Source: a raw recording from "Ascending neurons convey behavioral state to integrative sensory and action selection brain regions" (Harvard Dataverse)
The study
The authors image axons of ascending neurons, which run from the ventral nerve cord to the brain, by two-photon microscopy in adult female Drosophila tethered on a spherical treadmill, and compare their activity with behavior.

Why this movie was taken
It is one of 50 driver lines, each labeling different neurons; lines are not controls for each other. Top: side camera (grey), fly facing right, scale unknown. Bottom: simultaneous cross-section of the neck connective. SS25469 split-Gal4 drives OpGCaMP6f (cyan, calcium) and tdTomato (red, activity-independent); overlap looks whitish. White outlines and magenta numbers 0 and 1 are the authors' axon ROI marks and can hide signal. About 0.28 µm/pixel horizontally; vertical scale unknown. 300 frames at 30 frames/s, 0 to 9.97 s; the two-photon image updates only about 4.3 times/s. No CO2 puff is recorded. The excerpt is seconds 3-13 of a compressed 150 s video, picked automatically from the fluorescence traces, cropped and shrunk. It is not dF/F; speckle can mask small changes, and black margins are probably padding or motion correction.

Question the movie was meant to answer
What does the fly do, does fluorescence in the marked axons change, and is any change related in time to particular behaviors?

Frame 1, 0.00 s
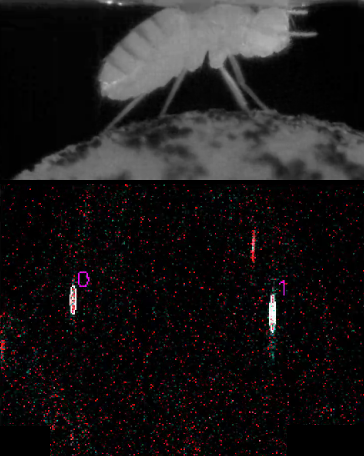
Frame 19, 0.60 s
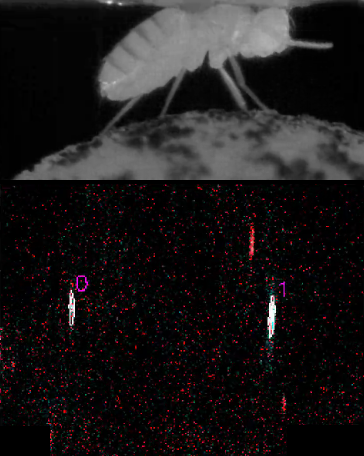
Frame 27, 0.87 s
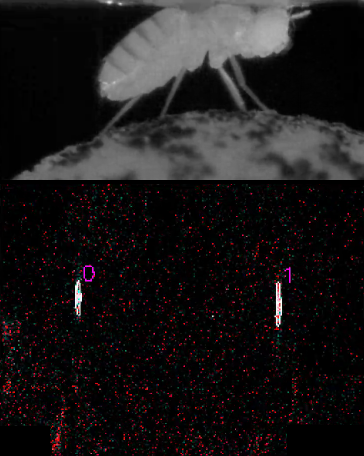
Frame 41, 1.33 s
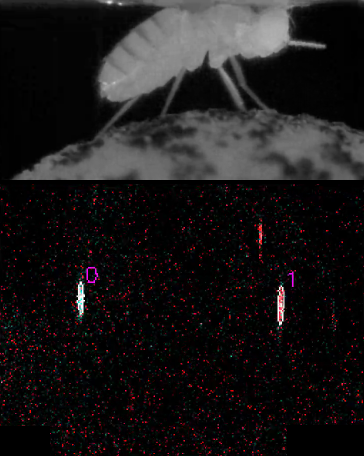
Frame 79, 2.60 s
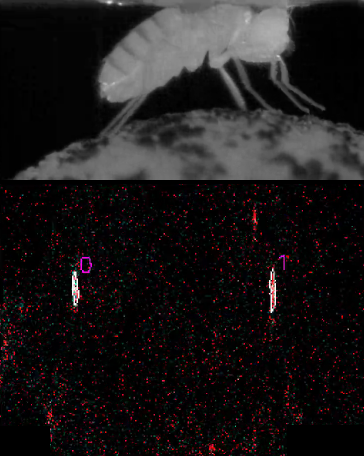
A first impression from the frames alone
The two axons take turns within head grooming, with axon 1 early and axon 0 late in both bouts. Seen: in the first bout axon 1 is OpGCaMP6f-bright to about 0.63 s and then dims, while axon 0 is bright from 0.87 to 1.80 s. In the second bout axon 1 rises first (3.43 s), axon 0 joins by 3.70 s, axon 1 fades from about 5.07 s, and axon 0 is richest from 5.07 to 5.77 s. Axon 1's tdTomato stays nearly level across its swings, which argues against focus alone. Inference: if this is a left-right pair, each cell may report a side, target, contact or force, so a label of 'head grooming' would hide a finer code. The same order appears twice, but n is 2 and the first bout's start was not recorded.

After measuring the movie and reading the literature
Paired grooming axons swap in one bout
While one fly cleaned its head, two paired nerve fibres running to the brain swapped activity outright in one of two cleaning bouts and overlapped in the other; the source paper already says this pair is sometimes active out of step.

What could not be tested comes first. Whether each axon follows one leg, head roll, contact or force needs joint angles and dF/F from many bouts and flies; none are here. The one available test, whether axon 1 follows sweeping of the near eye, failed in one of two bouts.

SS25469 labels a pair of ascending neurons that the authors call eye-groom neurons. In this one fly the two axons exchange activity cleanly in one of two head-grooming bouts. In bout 1, axon 1 is bright in calcium to 0.63 s and dimmer at 0.87 s, while axon 0 does the reverse at the same image. The correlation is -0.98, which none of 42 circular shifts reaches, and tdTomato stays nearly level.

Bout 2 is looser. Axon 1 rises first by about one image, both are high for about a second, axon 1 fades while axon 0 stays bright, then axon 1 rebounds. Its anticorrelation is matched by 3 of 42 shifts, and over both bouts by 5 of 42. 'Axon 1 early, axon 0 late' describes dominance in two of two bouts, but the first bout's start was cut off by the excerpt. 'Take turns in both bouts' is too strong.

Could the rendering or excerpting have produced it? Saturation could produce the one-image lag in bout 2, and the automatic window choice, based on fluorescence, favours eventful seconds. Neither makes opposite changes. Tissue shift is harder: both axons move about 5 pixels sideways around the bout-1 swap, and regressing out both positions removes the anticorrelation. However, position fitted outside grooming predicts that both axons should dim, whereas axon 0 brightened; it predicts no dimming of axon 1 in bout 2, which occurred. Part of axon 1's fall in bout 1 may be shift; axon 0's rise is not explained by it.

The side camera shows that the grooming changes at the same moment: near-leg crossings of the lower eye stop, mostly one leg shows beyond the head and the head outline changes. This is one event. It suits side- or target-specific drive, which I put at about 50%, with a fixed order or adaptation next (25%). The cause is inferred.

The core is in print: the source paper says that this pair was 'sometimes asynchronously active only during eye grooming' and relates unilateral innervation to pair synchrony. Head-groom axons with one-sided antennal touch are a close parallel. What remains is a within-bout order and one swap with a movement change, in one fly. No other movie of the line was available; two other lines showed no swap but hardly groomed.

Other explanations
1. Fixed order or adaptation within a bout: about 25%. For: same order of dominance in 2 of 2; axon 1 fades during continued grooming in bout 2. Against: bout 1 is seen from its middle; axon 1 rebounds at 5.77 s; bout-1 swap falls on a movement change.
2. A shared grooming signal that looks staggered through saturation, different baselines and slow decay: about 15%. For: bout 2 overlaps and its anticorrelation is not beyond circular shifts. Against: bout 1's opposite changes, including axon 0's rise from 118 to 183.
3. Tissue shift, focus or display: about 10%. For: 5 px lateral shift at the swap; both-position regression removes the bout-1 anticorrelation. Against: position fitted outside grooming predicts the wrong sign for axon 0; red is level; a global display change cannot act in opposite directions.

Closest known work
PMC10076225 (opened; nearest): same neurons and dataset, asynchronous activity during eye grooming reported. Left as new: only the within-bout order and one swap coinciding with a movement change.
PMC9605690 (opened, passages): a head-groom pair in the connective (proposed DNx01, from the antennae) asymmetrically active when flies touch one antenna; same idea, different neurons.
PMC6197219 (opened, passages): left and right DNa01 weakly correlated (r = 0.53) and side-specific in turning; dorsal moonwalker ascending neurons synchronous (r = 0.96); different behaviour.
PMC8694699 (opened, passages): head sweeps described as in-phase leg movements alternating with rubbing; no axon recordings in the passages read.
PMC13246004 (opened, passages): connectome of head bristle circuits with ascending inputs; no activity by side found.

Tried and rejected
Near-eye sweeping as predictor of axon 1: fits bout 1, fails bout 2. Antenna visibility as head-pose proxy: rho 0.42 with axon 1, 0.35 with axon 0, 0.12 with their difference; no use. Front beat power: rho +0.54 with axon 0, -0.53 with axon 1, post hoc on 21 autocorrelated images; not relied on. Whole-clip lag maximum (4 images, r = 0.63): set by the two bouts; not used. Whole-clip correlation of the ratios is +0.26, i.e. the axons are not anticorrelated overall. Regression with ROI area removes the effect but is partly circular, since area rises with cyan (r = 0.50, 0.59).

